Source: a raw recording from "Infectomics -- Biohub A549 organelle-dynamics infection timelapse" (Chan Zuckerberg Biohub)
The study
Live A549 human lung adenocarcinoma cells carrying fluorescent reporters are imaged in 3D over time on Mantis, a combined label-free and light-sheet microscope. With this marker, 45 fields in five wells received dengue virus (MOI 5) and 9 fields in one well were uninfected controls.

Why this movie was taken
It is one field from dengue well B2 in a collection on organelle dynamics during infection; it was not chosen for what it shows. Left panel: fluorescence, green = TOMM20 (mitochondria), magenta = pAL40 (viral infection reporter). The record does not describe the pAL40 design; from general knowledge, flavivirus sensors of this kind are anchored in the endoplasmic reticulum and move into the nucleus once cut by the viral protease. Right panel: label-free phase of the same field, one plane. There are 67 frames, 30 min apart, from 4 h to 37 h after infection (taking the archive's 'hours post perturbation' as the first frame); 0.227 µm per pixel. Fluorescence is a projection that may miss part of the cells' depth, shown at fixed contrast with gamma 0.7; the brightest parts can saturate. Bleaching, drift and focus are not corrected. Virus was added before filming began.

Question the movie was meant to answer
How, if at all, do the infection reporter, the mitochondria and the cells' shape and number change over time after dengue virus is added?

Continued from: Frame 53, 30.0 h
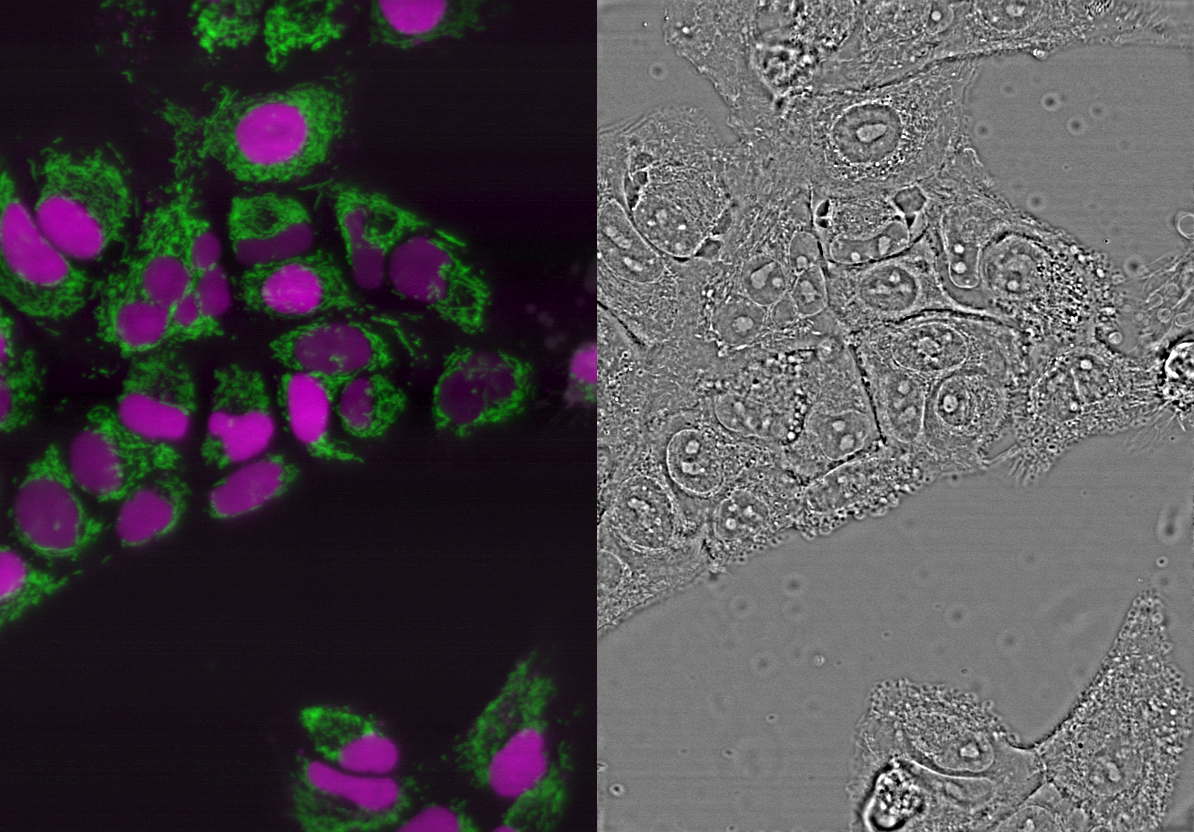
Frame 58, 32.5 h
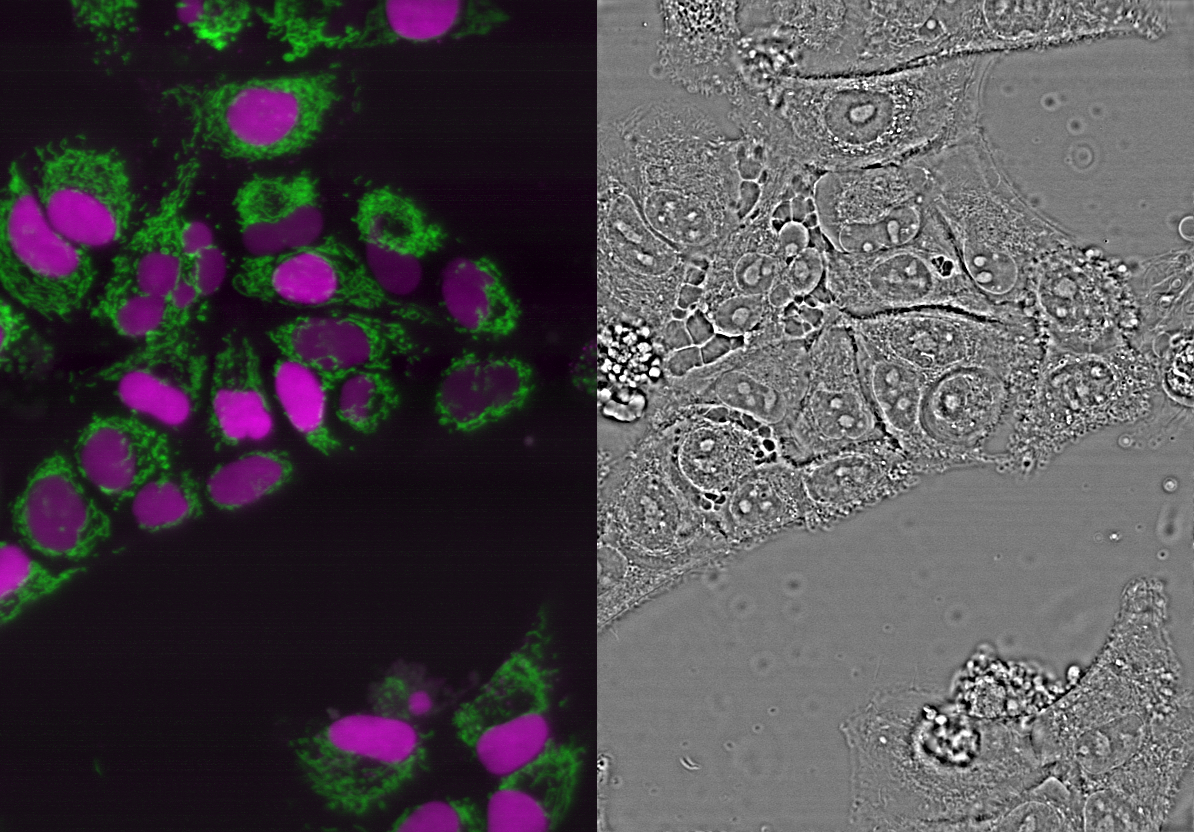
Cell death is accelerating, now clearly including another cell that had carried nuclear pAL40. In the lower group, the upper cell of the touching pair, sister of the cell that collapsed at 25.5 h, is flat at 30.0 h but a blebbed mass by 30.5 h. Its TOMM20 network then fades to a dim tangle while pAL40 spreads as haze and condenses into a small body, fitting apoptosis with leakage. Both daughters of the lone cell have thus died within 5 h of each other. A left-edge cell collapses between 31.5 and 32.0 h. At the far right, pAL40 turns hazy and disappears, as if the dead cell's membrane failed. Uninfected fields of this age lose few cells, which favours dengue as a cause, but many reporter-filled neighbours survive.

From about 30.5 h, chains of clear compartments grow around the large multinucleate cell, probably gaps still bridged by adhesions, though vacuoles could look similar. The vesicle-laden cell loses its beads and survives, so that stress was reversible.

In the upper-right island cell, mitochondria close into a ring beside the nucleus, perhaps around a centrosome-Golgi region or viral membranes. Most networks persist without general fragmentation.

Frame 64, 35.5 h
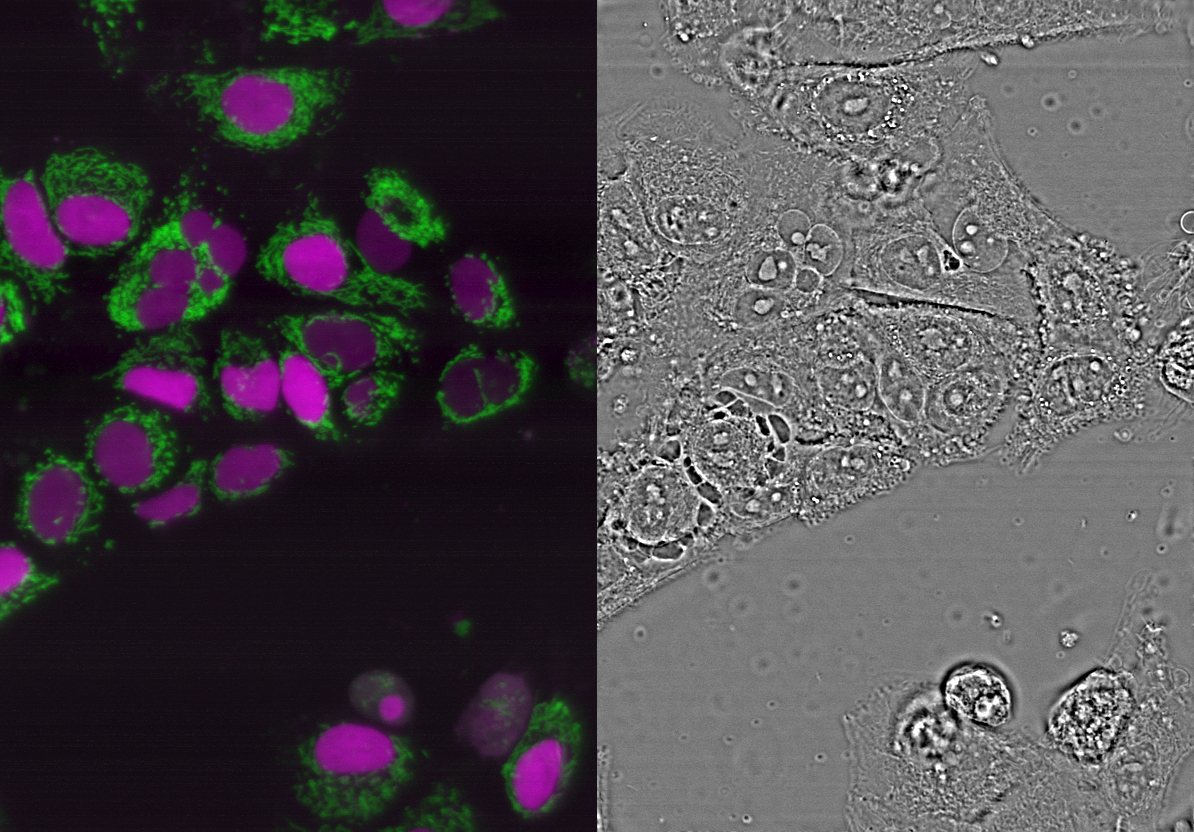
Death now reaches a cell whose reporter was dim throughout. The upper island cell, its borders already gaping at 30.0 h, stays flat until 33.5 h, then collapses by 34.0 h into a blebbed mass with dim TOMM20 clumps. Its nuclear pAL40 was weak but well above its cytoplasm, so it was probably an infected low expresser rather than a bystander; reporter brightness does not tell how close a cell is to dying.

In the lower group, a cell with strong nuclear pAL40 blebs by 33.0 h, then its reporter spreads through a rounded body with little TOMM20, fitting apoptosis and nuclear breakdown. Its lower neighbour instead becomes smooth with dispersed reporter by 34.0-34.5 h, and a reporter-filled nucleus is back by 35.0 h. This was probably mitosis, though two daughters are not clear.

The compartments around the large cell close while new ones ring two lower-left cells, favouring reversible intercellular gaps over vacuoles. The large cell's mitochondria retract into a denser mass as its upward strand breaks up, probably through contraction. Other survivors mostly keep networks.

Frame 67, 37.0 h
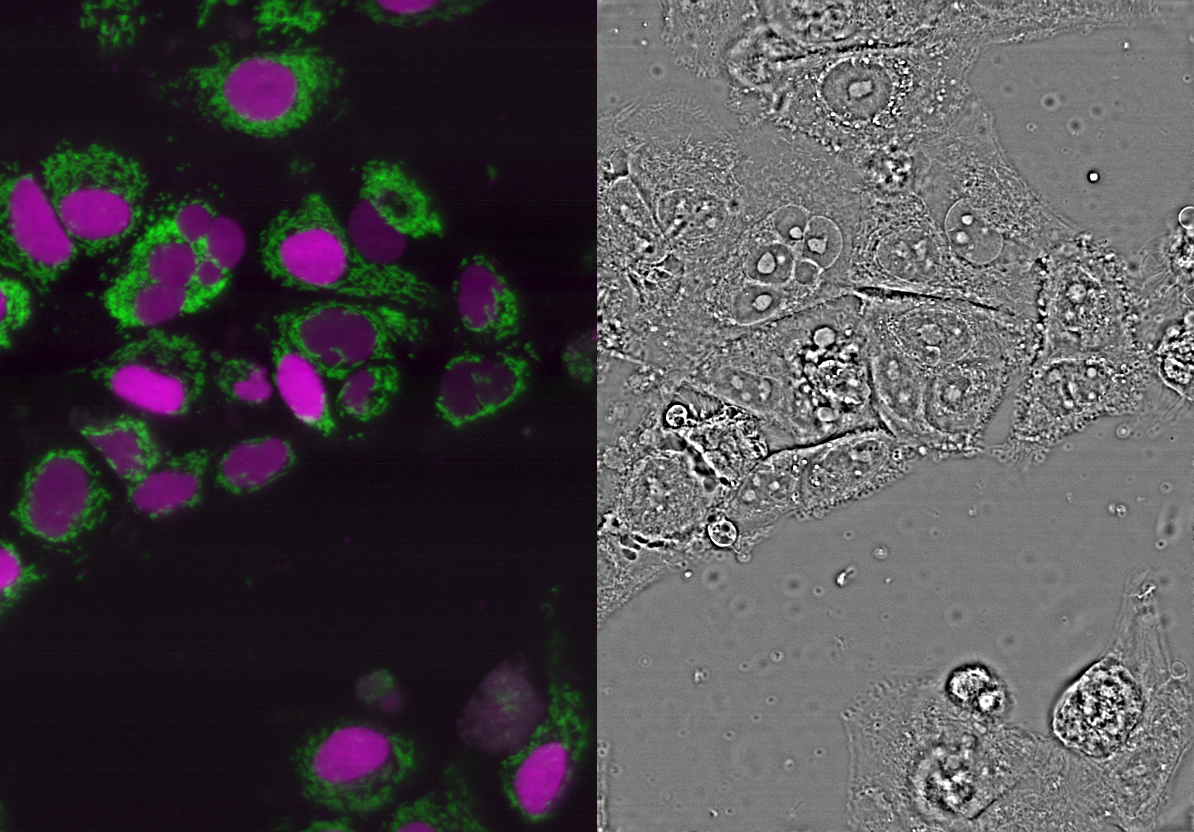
Death continues to strike single cells abruptly, reaching another cell with strong nuclear pAL40. In the island, the cell with a notched nucleus is still flat at 36.5 h, but by 37.0 h it is a blebbed mass with its TOMM20 network shrunk to a remnant and its pAL40 reduced to a small lobed body. This fits apoptosis with nuclear condensation and reporter loss.

The lower-left cell ringed by clear gaps contracts in the same half hour. It throws out blebs and its nucleus becomes angular, but it keeps mitochondria and nuclear reporter, so stress or early death are both possible. Those gaps may therefore sometimes precede collapse, which qualifies the earlier view of them as reversible.

In the lower group, the cell that died at 30.5 h loses its compact pAL40 by 36.5 h, probably through membrane failure.

Most reporter-filled cells end attached with networked mitochondria. Uninfected fields reach the same age with dark nuclei, ongoing divisions and only occasional deaths, so dengue probably drives both the reporter entry and much of this loss. What triggers death in each cell is not shown.

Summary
Dengue RNA is translated at the ER, where NS2B-NS3 protease matures the viral polyprotein. In similar sensors, that protease releases the reporter into nuclei from about 8 h, and never in uninfected cells (PMC9640912). Here pAL40 was mainly cytoplasmic at 4 h. One nucleus outshone its cytoplasm by 7 h, and almost all did by 13 h; brightness rose until about 17.5 h, then largely plateaued, and in the brightest cells fell by about half between 25 and 37 h.

Infection did not stop early proliferation. Divisions finished around 6 h (two cells), 6.5 h, 13 h, 15.5 h and 16.5 h, the last three in cells already holding nuclear reporter. Their mitochondria broke up at mitosis and re-formed networks within about an hour. No later division is certain. Early blebbing cells re-spread.

Later, death became prominent. One cell collapsed by 20.5 h, one at 25.5 h, and six more from 29.5 to 37 h, several of them with clearly filled nuclei. Dying cells blebbed, lost TOMM20 signal, and condensed or leaked pAL40. Most survivors kept perinuclear mitochondrial networks.

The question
The movie largely answers it. pAL40 goes from cytoplasm to nucleus (4, 9.5 and 13 h). In two uninfected fields from one well, nuclei stay darker than their cytoplasm to 37 h, while dengue fields in two other wells repeat the shift, so entry reports infection rather than leakage. Mitochondria show no consistent infection-linked fragmentation or elongation before death: their segments lengthen slightly with time in uninfected cells too. TOMM20 dims by more than half in both, which fits bleaching. Living cells mostly stay flat; dying cells become blebbed or rounded (26.5 and 37 h). Cell number rises early through division, with some cells probably crawling in, then deaths offset this. The uninfected fields show about one or two deaths each and keep dividing, so dengue probably contributes to the loss.

One uninfected well is a thin control, the cause of each death is not reported, and saturation and bleaching limit reading of the plateau.

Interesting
1. Brightness misleads; the nucleus-to-cytoplasm ratio does not. The dim upper island cell looked unresponsive, yet its nucleus exceeded its cytoplasm by 13 h and it died by 34 h, while the strongest responder survived 30 h after filling. Both daughters of the lone cell died, 5 h apart, while both daughters of a central island cell lived. The observation is firm; shared virus load or chance could explain the sister pairs. Lineage tracking in all fields, with endpoint NS3 and caspase staining, would test it.

2. Cells with filled nuclei divide, and their daughters refill within about an hour. Soluble, already cleaved reporter is probably re-imported, though uncut reporter might also enter during mitosis. I am confident of the divisions, moderately of the mechanism. A cleavage-resistant reporter or protease inhibitor would test it.

3. Clear compartments open along cell borders from about 27 h, closing around several cells but preceding collapse of the upper island cell and contraction of a lower-left one. They also appear in another dengue well and were not seen in the uninfected frames examined. Weakening adhesion is a low-confidence guess; vacuoles remain possible. Membrane and E-cadherin imaging would distinguish them.

